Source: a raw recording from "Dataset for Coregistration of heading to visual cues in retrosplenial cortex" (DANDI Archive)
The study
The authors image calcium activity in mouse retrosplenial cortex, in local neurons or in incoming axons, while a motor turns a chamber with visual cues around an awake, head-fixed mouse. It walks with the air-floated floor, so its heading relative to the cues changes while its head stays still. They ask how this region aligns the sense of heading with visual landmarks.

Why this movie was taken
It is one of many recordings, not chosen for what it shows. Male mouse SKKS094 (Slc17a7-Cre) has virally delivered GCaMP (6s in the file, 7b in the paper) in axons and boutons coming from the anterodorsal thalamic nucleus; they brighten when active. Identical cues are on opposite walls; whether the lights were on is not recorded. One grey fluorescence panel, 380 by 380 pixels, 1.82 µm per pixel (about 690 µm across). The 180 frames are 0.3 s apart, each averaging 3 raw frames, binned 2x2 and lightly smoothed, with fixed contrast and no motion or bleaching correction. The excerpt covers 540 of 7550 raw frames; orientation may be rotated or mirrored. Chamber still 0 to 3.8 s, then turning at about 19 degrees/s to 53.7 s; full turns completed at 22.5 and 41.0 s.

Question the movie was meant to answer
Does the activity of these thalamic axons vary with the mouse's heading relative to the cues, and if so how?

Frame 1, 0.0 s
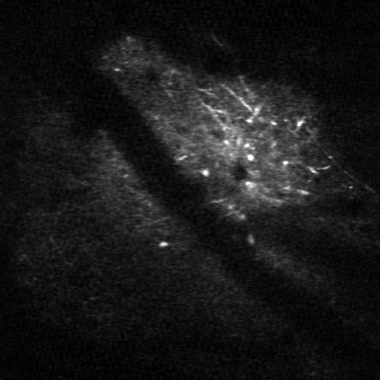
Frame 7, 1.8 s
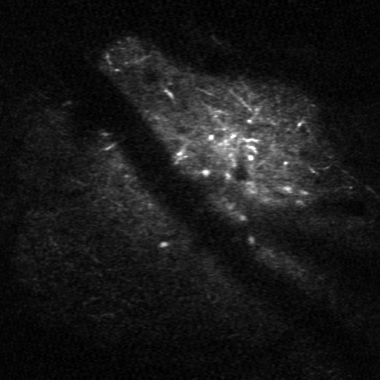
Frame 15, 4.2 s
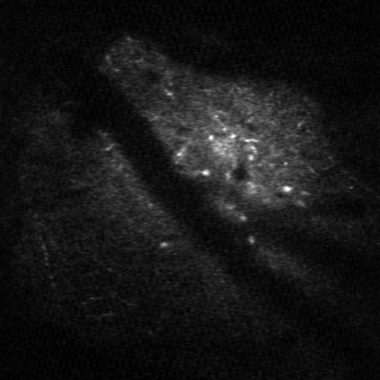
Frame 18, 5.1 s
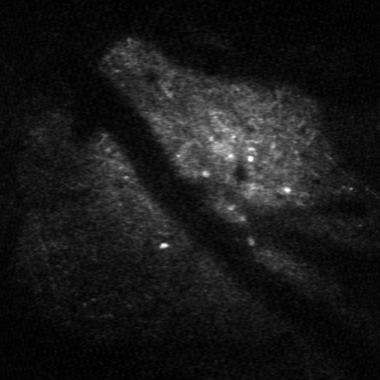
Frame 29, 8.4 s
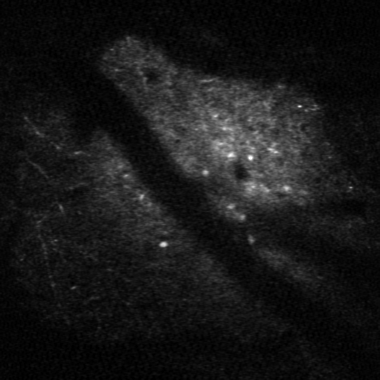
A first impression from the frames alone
Three axon groups may switch on in the same order on turns one and three, at different cue headings and a faster pace. Seen: the straight-axon group is active at 0 to 1 s, the near-bank process with far-bank fibres at about 10.8 s, and the rod-like group with the parallel fibres from 13.8 s. Later the same order appears as straight axon and vessel-edge process at 41.4 s, near-bank set at 44.7 s, then rods and apparently the parallel fibres again at 45.9 s. The last two steps fell near 135 and 194 degrees first, and near 72 and 95 degrees later. Established: head direction cells are thought to keep their relative order even when the whole representation rotates away from landmarks. Inference: the internal heading may keep its sequence while its offset and gain relative to the cues change. Against it, the near-bank set also fired at 16 and 24 s, and the rods fired again at 51 s, without the full sequence.

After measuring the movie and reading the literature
Thalamic axon groups repeat, but order is unproven
Three sets of direction-related brain fibres lit up in the same order on two of three turns of the room, but two of the sets also lit up at other times and the repeat is no better than chance would give, so this one clip does not show an internal compass running at a changed speed.

First, what could not be tested: the claim needs a heading ring decoded from the full 7550-frame recording, with lighting and movement. Neither is available here. The tests that could be run do not support it.

The fibres are axons from a thalamic nucleus rich in head direction cells. The claim is that three sets light up in the same order on two turns, at different cue headings and a faster pace, as if an internal compass had kept its sequence while slipping from the walls.

The events are real. On fixed pixels, the vessel-edge process and part of a straight axon peak at 0.6 and 41.7-42.0 s, the near-bank set at 11.1 and 45.0 s, and the rods at 14-17 and 45.9 s, with the parallel fibres only weakly the second time. The order therefore occurs on 2 of 3 turns. But the first set fires at nearly the same heading both times, and the brightest straight fibre at 0 s is not the one seen at 41 s. Focus is fairly steady (static structure correlates at 0.84 between early and late blocks), so these are not artefacts of the plane moving. The excerpt does cut off the events at 0 s.

The sequence is not distinctive. The near-bank set fires 4 times and the rods 3 times. With those counts per turn, random timing gives this order on both turns 45% of the time, or 8% if only the first set is held fixed. Across all clusters active in both periods, order does not carry over (rho -0.04, n 8; 0.12, n 10), although simulated order with 2 s jitter would be detected over 90% of the time. Against this reading, leaving out two clusters of uncertain identity gives rho 0.71, p 0.03; the remaining signal is then mainly the selected sets. A ring of constant gain fits no better than random times (p 0.56), a test with good power only for sharp tuning. In 4 other axon movies none reaches p 0.05, but the three testable ones all lean positive.

The main movie also shows little tying of patterns to chamber heading, with a trend for paired events (p 0.07). The cause, whether drift, darkness or too few turns, is untested.

Coherent drift and underestimated rotation are already described for thalamic head direction cells (PMC9770022; PMC10060160), and the source paper reports coherent remapping, weaker decoding in the dark and a drifting-network model. If right, the idea would be an expected instance in a new setting. The most likely account, for these three groups in this clip, is chance ordering of axons selected after viewing.

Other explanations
1. Internal heading drifting coherently away from the cues, perhaps in darkness, at variable pace (about 25%). For: no same-heading recurrence excess in the main pattern matrix; 2 states (C; 31 s with 49 s) return at other headings; all three testable other movies lean positive. Lights may have just changed (clip begins at a rest, inferred from Methods). Against: B fires 4 times and C 3, with C at 46 and 51.6 s and another state (49 s) between. A variable or reversing gain remains possible.
2. Axons fixed to cue heading (about 5% for all groups): A fits (3 vs 17-23 deg), B and C do not.
3. Focus change or motion revealing different fibres (about 2% as main cause): static structure stays correlated, mean 0.93 between neighbouring 3 s bins, 0.84 between 0-20 s and 40-54 s. A modest change remains, which could hide some recurrences.
4. Movement, arousal or turning-speed drive (about 3%): not testable, no behaviour record here.

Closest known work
Nearest: PMC9770022 (opened, passages): rat ADN HD cells under head-fixed passive rotation; rotation speed underestimated by about 4-5 deg/s, preferred directions drift, co-recorded pairs coherent except marginally (p 0.0575) in dark rotation. Same: offset and pace change with relations largely kept. Differs: whole rat rotated, electrodes, not axons in RSC.
PMC10060160 (opened, passages): imaged mouse thalamic HD populations; offset drifts in darkness, cue-driven resets, near one-dimensional ring when stable. Its 'network gain' is bump amplitude, not turning pace.
PMC10082791 (opened): source; coherent remapping, dark drift in its model. PMC10932540 (abstract only): ADN and RSC HD nearly synchronous.
Left as new if the claim held: only the setting, ADN axons in RSC with the head still and the chamber turning.

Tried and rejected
Whole-pattern recurrence matrix in 5 movies: no clear matched-heading band; rec_16005587 has a small excess in the 0-30 deg bin (-0.043 against about -0.07). The matrix does find recurrences visible by eye (15-20 s with 46 and 52 s).
Whole-frame template traces: mostly one-off patterns.
Clusters firing at 0 and 48.9 s as counterexamples: shape partly matches, identity uncertain; on a ring they need not break cyclic order, so they are not used as a refutation, but they decide the rank test's outcome.
Random-time null for heading locking replaced by a permutation null.
Excerpting and averaging: 0.9 s of temporal smoothing at most cannot create a 4 s gap, but the excerpt cuts the events at 0 s and ends turn 3 early, and limits the sample to under three turns; this is enough to make a coincidental order look like a pattern.

